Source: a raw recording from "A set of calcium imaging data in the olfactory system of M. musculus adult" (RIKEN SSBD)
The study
Two-photon calcium imaging in living adult mice of olfactory sensory neurons and of mitral/tufted cell dendrites in olfactory bulb glomeruli, under controlled nasal airflow. Series vary airflow rate, airflow pattern (periodic or continuous), odor and dilution.

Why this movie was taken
It is one trial of many, here benzaldehyde 1:100 with one artificial sniff per 0.6 s (inferred from labels and signals). The cells are inferred to be mitral/tufted, with dendrites in glomeruli; they carry GCaMP (variant not recorded), brighter when calcium rises. Both panels show the same 509 x 24 µm strip, 0.66 µm per pixel. Top: fluorescence in gray. Bottom: dF/F against the mean of 47-52 s; black no change, red +30%, yellow +80%, white +150% or more (clipped), blue -25%, cyan -50%. The 207 frames, 0.106 s apart, each average 3 scans and cover 47.0-68.8 s of a 76 s recording. Odor onset, about 54 s, is inferred from sampled trials of the series; offset is not given. dF/F is blurred (4 µm), detector offset is not subtracted, and motion and bleaching are uncorrected. No glomerulus is labelled.

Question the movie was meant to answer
Does calcium in this strip change during the odor trial under periodic airflow, and if so where, when and in which direction?

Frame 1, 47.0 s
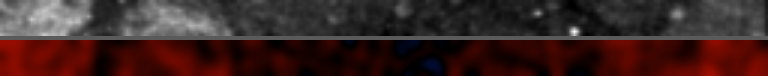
Odorant receptor neurons in the nose send their axons to the olfactory bulb, where axons from neurons sharing a receptor converge on a glomerulus and release glutamate onto mitral and tufted cell dendrites. Those dendrites, presumed to carry the GCaMP here, take up calcium when excited, while periglomerular and short-axon interneurons can hold them down. Each inhalation delivers odor in a pulse, and in other work many receptor neurons also respond to airflow itself, so glomeruli can follow the sniff rhythm without added odor. This trial asks what benzaldehyde, arriving at about 54 s, adds to or subtracts from activity paced at one artificial sniff per 0.6 s.

The dendrites are now in their pre-odor state. Two bright neuropil patches at one end, split by a darker gap, are probably glomerular tufts; the dimmer tissue beyond holds small bright spots, perhaps dendrites in cross-section or small cell bodies. Calcium signal sits modestly above the baseline mean, below about +30%, in both patches and at the far end, but near zero between them, with slight dips mid-strip. Regions this far apart rising together would fit a shared sniff-driven peak, but one frame cannot separate that from slow drift, bleaching or motion.

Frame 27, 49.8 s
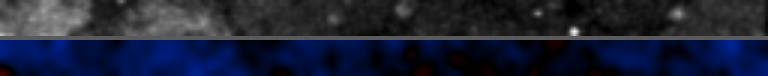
The dendrites are cycling between calcium peaks and troughs before any odor arrives, most likely because airflow paces their receptor-neuron input. Every 0.6 s both bright patches and the far end rise above the baseline mean and fall below it again, passing through five troughs by 49.8 s. The swing is largest in the end patch, from about +15% to -18%, smaller at the far end, and about +8% to -9% in the second patch. Such regular reversals rule out bleaching or slow drift as the main cause. The trough is probably just calcium clearing between sniffs: being below the mean is not in itself evidence of inhibition.

The regions are not in perfect step. At 47.4 s the end patch and the far end have already risen while the second patch is still low, and at 48.4 s those two have dropped while the second patch is still at baseline. Over whole cycles the second patch trails the ends by roughly 0.07 s, a tenth of the sniff, perhaps from differing receptor input or local inhibition. Uniform motion or laser flicker would not readily produce that offset. Mid-strip tissue modulates weakly, by only 3-4%.

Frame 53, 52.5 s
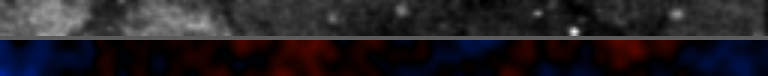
The dendrites are still following airflow alone, before the inferred odor onset, and their timing differences recur. The end patch and far end peak together on each sniff, for example at 51.1 s at roughly +12 to +15% above the mean, and drop together, reaching about -20% in the end patch and -14% at the far end at 52.1 s. By 52.5 s both have passed another peak and are falling again.

The second patch and adjoining tissue lag slightly. They are still near or just above baseline at 50.2 and 52.5 s, when both ends have already dropped, as is the area just short of the far end at 50.7 and 52.5 s. Over whole cycles the delay is about 0.07 s for the second patch and 0.08 s for that area, roughly a tenth of a cycle, and the weakly modulated mid-strip tissue shares it at 3-4% amplitude. Different receptor-neuron latencies, slower calcium clearance or delayed release from interneuron inhibition could produce this. With such pre-odor swings, any benzaldehyde effect must be judged over whole sniff cycles, not single frames.

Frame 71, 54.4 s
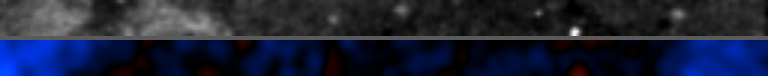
The dendrites in the end patch and at the far end are still following the sniff. Both peak together near 52.9, 53.5 and 54.1 s, at about +12 to +14% in the end patch and +8 to +10% at the far end, and fall well below the mean at 53.2 and 53.9 s and again at 54.4 s. That fits calcium rising with each 0.6 s airflow pulse and clearing before the next.

The area just short of the far end follows about 0.08 s behind, so it is still low at 52.8 s when the ends have risen, and still raised at 53.1 s when they have begun to fall. It is a delayed partner rather than an opposite one. The second patch also joins every one of these sniffs, at a modest +5 to +7%.

Benzaldehyde may just be arriving, but no dendrite shows a clear response. The end patch trough at 54.4 s, about 16% below the mean, is no deeper than the air-only troughs of 18-20% before it, so there is no sign yet of inhibition or lost sniff drive. Reduced peaks in coming cycles would be needed to show real suppression.

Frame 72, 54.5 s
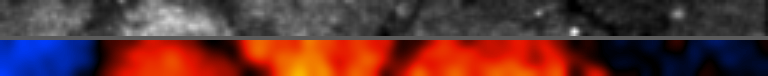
Mitral/tufted dendrites across the middle of the strip have just taken up calcium almost together, probably their first strong drive from benzaldehyde. Within about 0.1 s the second patch rises from near baseline to an average of about +26%, and +35% in its core, and two territories beyond it rise further, the nearer averaging about +40% and the farther just over +30%. This exceeds the pre-odor swings seen so far, and the small bright spots largely hold their positions, so motion is an unlikely cause. An ordinary sniff peak cannot account for it: at this point of the cycle all these regions were near their trough on air alone. Repetition on coming sniffs would confirm the odor drive.

Narrow, weakly responding gaps separate the three territories. They are probably neighbouring glomeruli, each rising as a unit because its dendrites share receptor-neuron input, so the mid-strip tissue I first read as scattered dendrites or cell bodies is largely glomerular neuropil.

The end patch, about 17% below the mean, is simply at its usual sniff trough, so its low level is not yet a response. The far end has already recovered to within a few percent of baseline, and this small lead is the only hint that the two ends may be parting.

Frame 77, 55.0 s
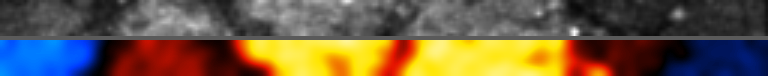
The two mid-strip glomerular territories now take up calcium strongly on a single sniff, the clearest sign that benzaldehyde is driving their mitral/tufted dendrites. The rise seen at 54.5 s was only its leading edge: by 54.6 s the nearer territory is mostly past +150%, and the farther one follows by 54.7 s. Both hold near there until 54.8 s, then fall to roughly +80-90% by 55.0 s, as input wanes and calcium clears. The second patch peaks at only about +33% and falls to half of that. The area just short of the far end joins briefly, reaching about +42% at 54.7 s and dropping below +10% by 55.0 s.

The end patch and far end have come apart. The far end peaks at about +25%, twice its air-only peak of +11%, so the sniff arrived and odor probably adds weak excitation there. The end patch reaches only about 7% below the mean at 54.6 s, where a +14% peak was due, then sinks to about -30%, deeper than any air-only trough. This missing peak favors real suppression over sniff phase, perhaps through interneuron inhibition recruited by the driven glomeruli, or weaker receptor-neuron input when odor is present. One cycle cannot settle which.

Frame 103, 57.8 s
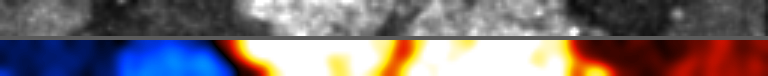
Benzaldehyde is now splitting the glomeruli by the sign of their response. In the two mid-strip territories, mitral/tufted dendrites refill with calcium on every sniff: most of both passes +150% near 55.3, 55.9, 56.5, 57.1 and 57.7 s, and between these peaks falls to roughly +55-75%. Input therefore still arrives in pulses, on a calcium level that no longer returns to baseline.

The second patch reverses, from about +20% at 55.1 s through baseline near 55.5 s to roughly -25 to -30% from 56.8 s on. It stays there even at 57.8 s, when its driven neighbours are high, so this is not a sniff trough; its rise at 54.5 s was transient. The end patch still cycles, but wholly below the mean, with peaks easing from about -14% to -8% and troughs near -30%.

The far end peaks at +22 to +25% on each of these sniffs, about double its air-only peaks, arguing against bleaching or lost airflow and suggesting weak odor drive. Interneurons recruited by the driven glomeruli could build the delayed suppression, but reduced receptor-neuron input is at least as likely: in other work, suppressed mitral/tufted calcium was nearly always matched by a drop in glutamate reaching the same glomerulus (PMC8059884).

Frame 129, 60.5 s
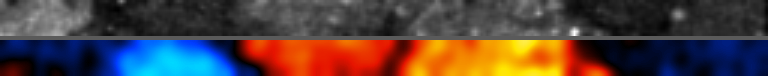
Benzaldehyde drive to the two mid-strip glomerular territories is probably beginning to fail. Their mitral/tufted dendrites had been cycling steadily, refilling on each sniff from 57.8 to 60.1 s and falling in between to about +50-65% in the nearer territory and +80-85% in the farther. The nearer one wanes over these sniffs: the share of it passing +150% at each peak drops from about 60% to under half, as if its input were adapting. At 60.4 s both reach an ordinary trough, but at 60.5 s, when earlier troughs had already given way to a steep refill, they fall further, to about +33% and +63%. Odor ending would explain this, but a single weak pulse could too; the next peak will tell.

Airflow still reaches the nose, since the end patch rebounds within 0.1 s from about -23% to -4%. That only equals its recent peaks under odor, so it is not yet released. Its suppression has eased slowly, with troughs shrinking from about -30% to -23%. The far end kept peaking at +20 to +23%.

The second patch instead deepens to about -37%, and -47% in its core, with little sniff rhythm. It thus stays suppressed through repeated strong excitation next door, from slow inhibition or withdrawn receptor-neuron input.

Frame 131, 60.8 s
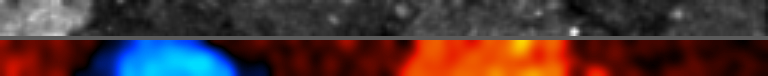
The nearer mid-strip glomerular territory has lost its benzaldehyde drive even though airflow still arrives. The end patch climbs from just below baseline to about +13% at 60.7 s and the far end rises to about +7%, as on a pre-odor sniff; the far end's peak is back to its air-only size after reaching +20% or more on every odor sniff. The driven dendrites should refill on this pulse, but they do not. This missing peak makes odor offset the likeliest explanation and argues against an isolated weak airflow pulse.

The nearer territory drops from about +33% to below +10%, whereas the farther one falls from about +63% to +48% and then barely further, to +45%. Its sniff-locked odor peak is missing too, but the levelling decline suggests that something still sustains it: residual odor, greater receptor-neuron sensitivity, slower calcium clearance or activity of its own.

The end patch regains a pre-odor-sized peak, so its suppression probably depended on odor or the driven neighbours' activity. The second patch stays near -36%, with no sniff peak: its inhibition, or its loss of receptor-neuron input, has a slower recovery.

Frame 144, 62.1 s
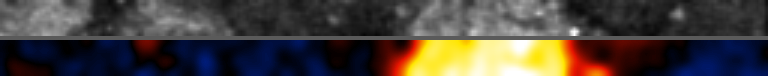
The farther mid-strip territory now enters a new, sustained state. Its mitral/tufted dendrites climb from about +45% to +97% by 61.0 s and +105% by 61.1 s, while the ends are falling to a trough, and hold between about +90% and +115%. Calcium merely clearing slowly could not rise again. The sniff still marks this territory, but weakly and inverted: it ripples by several percent, peaking at 61.1 and 61.6 s when the ends are low and dipping at 61.3 and 61.8 s when they are high. Sensor saturation is unlikely, since it cycled at higher levels during odor. Prolonged receptor-neuron firing or persistent mitral/tufted activity after inhibition lifts could sustain it.

The nearer territory instead settles slightly below baseline, so the two probably differ in receptor input or local circuitry. Its loss of drive still fits odor offset, though offset remains inferred.

The second patch is emerging from suppression in sniff-sized steps: near -35% until 61.4 s, about -16% at 61.6 s, -28% again at 61.9 s, then near baseline at 62.1 s. These rises also fall in the ends' troughs. Before odor this patch trailed the ends by only about 0.07 s, so its timing has shifted by nearly half a cycle. Delayed excitation, or inhibition that now dominates just after each airflow pulse, would explain this; the next trough will show whether recovery lasts.

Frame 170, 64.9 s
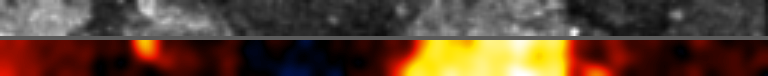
The second patch's mitral/tufted dendrites are regaining calcium peaks on every sniff, at the opposite phase to their air-only rhythm. Peaks climb steadily, from near baseline at 62.2 s to about +14% at 62.8, +27% at 63.4 and +34% at 64.0 and 64.7 s, each falling in a trough of the ends. The dips between them, when the ends are high, shallow from about -21% at 62.6 s to just above baseline at 64.4 s. Rising peaks and shallower dips fit fading suppression under an input that now arrives, or escapes inhibition, late in the cycle. In other work tufted and mitral cells peak at different times in the sniff (PMC7378796), so a change in which cells dominate the signal is also possible.

One small structure at this patch's edge rises above its surroundings from 62.1 s and pulses in step with them, its peaks growing from about +20% to +80% and its dips from below baseline to about +35-40%. It may be one cell body or dendrite sharing the patch's input on a raised level, though a small focal shift could contribute.

The farther mid-strip territory holds about +100-118%, with the same weak inverted ripple. Residual odor carried by airflow would be expected to pulse with the ends, as during the stimulus, so prolonged receptor-neuron firing or self-sustained mitral/tufted activity is favored. The nearer territory remains near baseline.

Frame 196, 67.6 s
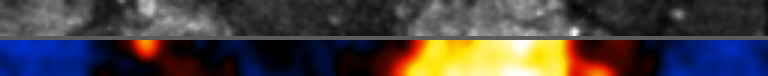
The second patch's mitral/tufted dendrites peak on every sniff, still while the ends are low, but the recovery crests and then fades. Peaks reach about +38% at 65.2 and 65.8 s, several times the air-only size, then shrink to +30% at 66.5, +20% at 67.0 and only +6% at 67.6 s. The dips between them rise to about +10% by 66.2 s and sink back to just below baseline by 67.4 s. Level and rhythm thus decline together, as in a rebound that overshoots and wanes; slowly returning inhibition or falling receptor-neuron input could do this. The small structure at the patch's edge follows the same course, with peaks falling from about +84% to +43% over dips of +30-50%, so it probably shares that input on top of a raised level.

The farther mid-strip territory holds about +97-112%, rippling weakly in step with the second patch, some 7 s after inferred offset, while the ends keep cycling. Airflow is thus intact, and prolonged receptor-neuron firing or persistent local activity remains the better explanation than sniffed residual odor. The area just short of the far end also peaks higher than before odor, at about +14-19%. The nearer territory stays near baseline, so persistence is not general.

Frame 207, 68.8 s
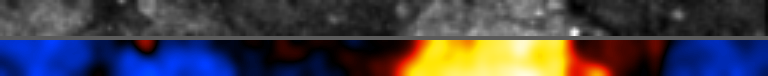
The second patch's mitral/tufted dendrites have nearly lost their sniff peaks and slipped below the baseline mean again. They fall from about +6% at 67.6 s to -8% by 68.0 s, show only a slight rise, to about -4%, in the ends' trough at 68.2 s, and reach about -15% overall, and -22% in the core, by 68.8 s. The small structure at its edge also declines, from about +43% to below +10%, which fits shared input. This continues the steady shrinking of peaks and dips since about 66 s, so a brief rebound giving way to renewed inhibition is a plausible cause, though weaker receptor-neuron input is possible.

Airflow persists: the ends peak at 67.8 and 68.4 s, with troughs at 68.2 and 68.8 s. The farther mid-strip territory slips only slightly, to about +90-100%, and still ripples weakly against the ends, while the nearer stays near baseline. Benzaldehyde thus probably left lasting, glomerulus-specific aftereffects, excitation in one and unstable recovery in another, both with sniff timing turned nearly opposite to the ends, although a single trial cannot exclude spontaneous drift in the second patch.

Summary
Receptor neurons, driven by each airflow pulse, presumably excite mitral/tufted dendrites within glomeruli, while local interneurons can restrain them. Before odor (47-54.4 s), dendrites at both ends of the strip cycled every 0.6 s within about 20% of the mean, and the second patch and tissue near the far end followed about 0.07 s behind. From 54.5 s, two mid-strip territories, probably glomeruli, took up calcium strongly, passing +150% by 54.6-54.7 s and then pulsing on a raised level until about 60.1 s. The far end's peaks doubled, from about +11% to +20-26%, over the same sniffs. The end patch missed its peak at 54.6 s and then cycled below the mean. The second patch rose briefly, then fell to about -25% by 56.8 s and -37% by 60.5 s. At 60.5-60.8 s the nearer territory returned almost to baseline, probably at odor offset. The farther one dipped to +45%, climbed past +100% by 61.1 s and stayed near +90-115% to 68.8 s, while the ends kept cycling. The second patch regained peaks from 61.6 s, now in the ends' troughs; they grew until 65.8 s, then faded.

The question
Yes: calcium changes in both directions, by region. The 57.8 s frame shows it best: most of both mid-strip territories exceeds +150%, the second patch is near -25%, and the far end peaks at about twice its air-only height. Compared with 54.4 s, the increase is unmistakable; the second patch's decrease outlasts sniff troughs. The 62.1 and 68.8 s frames show strong excitation persisting only in the farther territory. The movie answers clearly where, when and in which direction, but only partly whether benzaldehyde is the cause. Onset and offset are inferred, and there is no air-only trial or repeat. The end patch's suppression is weaker but consistent: every peak from 54.6 to 60.1 s stays below the mean, and a +13% peak returns at 60.7 s.

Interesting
1. The farther territory's calcium dips at inferred offset, climbs again and stays high for about 8 s, with only a weak sniff ripple opposite to the ends, although it pulsed strongly in step with them during odor. Prolonged receptor-neuron firing or persistent local activity could sustain it; in other work glutamate signals in some glomeruli also return slowly after odor (PMC8059884). The persistence is clear, its cause unknown. Imaging receptor-neuron terminals in the same glomerulus, and stopping airflow after odor, would help separate these.

2. The second patch rises briefly, is suppressed beyond inferred offset, overshoots, then sinks again by 68.8 s. Slow interneuron inhibition with a rebound is plausible, but so is reduced glutamate input, which usually accompanies such suppression (PMC8059884); the late fall could be spontaneous. Repeats, air-only trials, glutamate imaging and local GABA-receptor block would test this.

3. The second patch changes its place in the sniff: about 0.07 s behind the ends before odor, nearly opposite to them from 61.6 s on. Inhibition that now dominates after each pulse, delayed excitation, or a switch between tufted and mitral contributions could shift it. The shift recurs on a dozen sniffs and is secure within this trial; the mechanism is a guess. Faster imaging with recorded airflow, and separately labelled mitral and tufted cells, would test it.

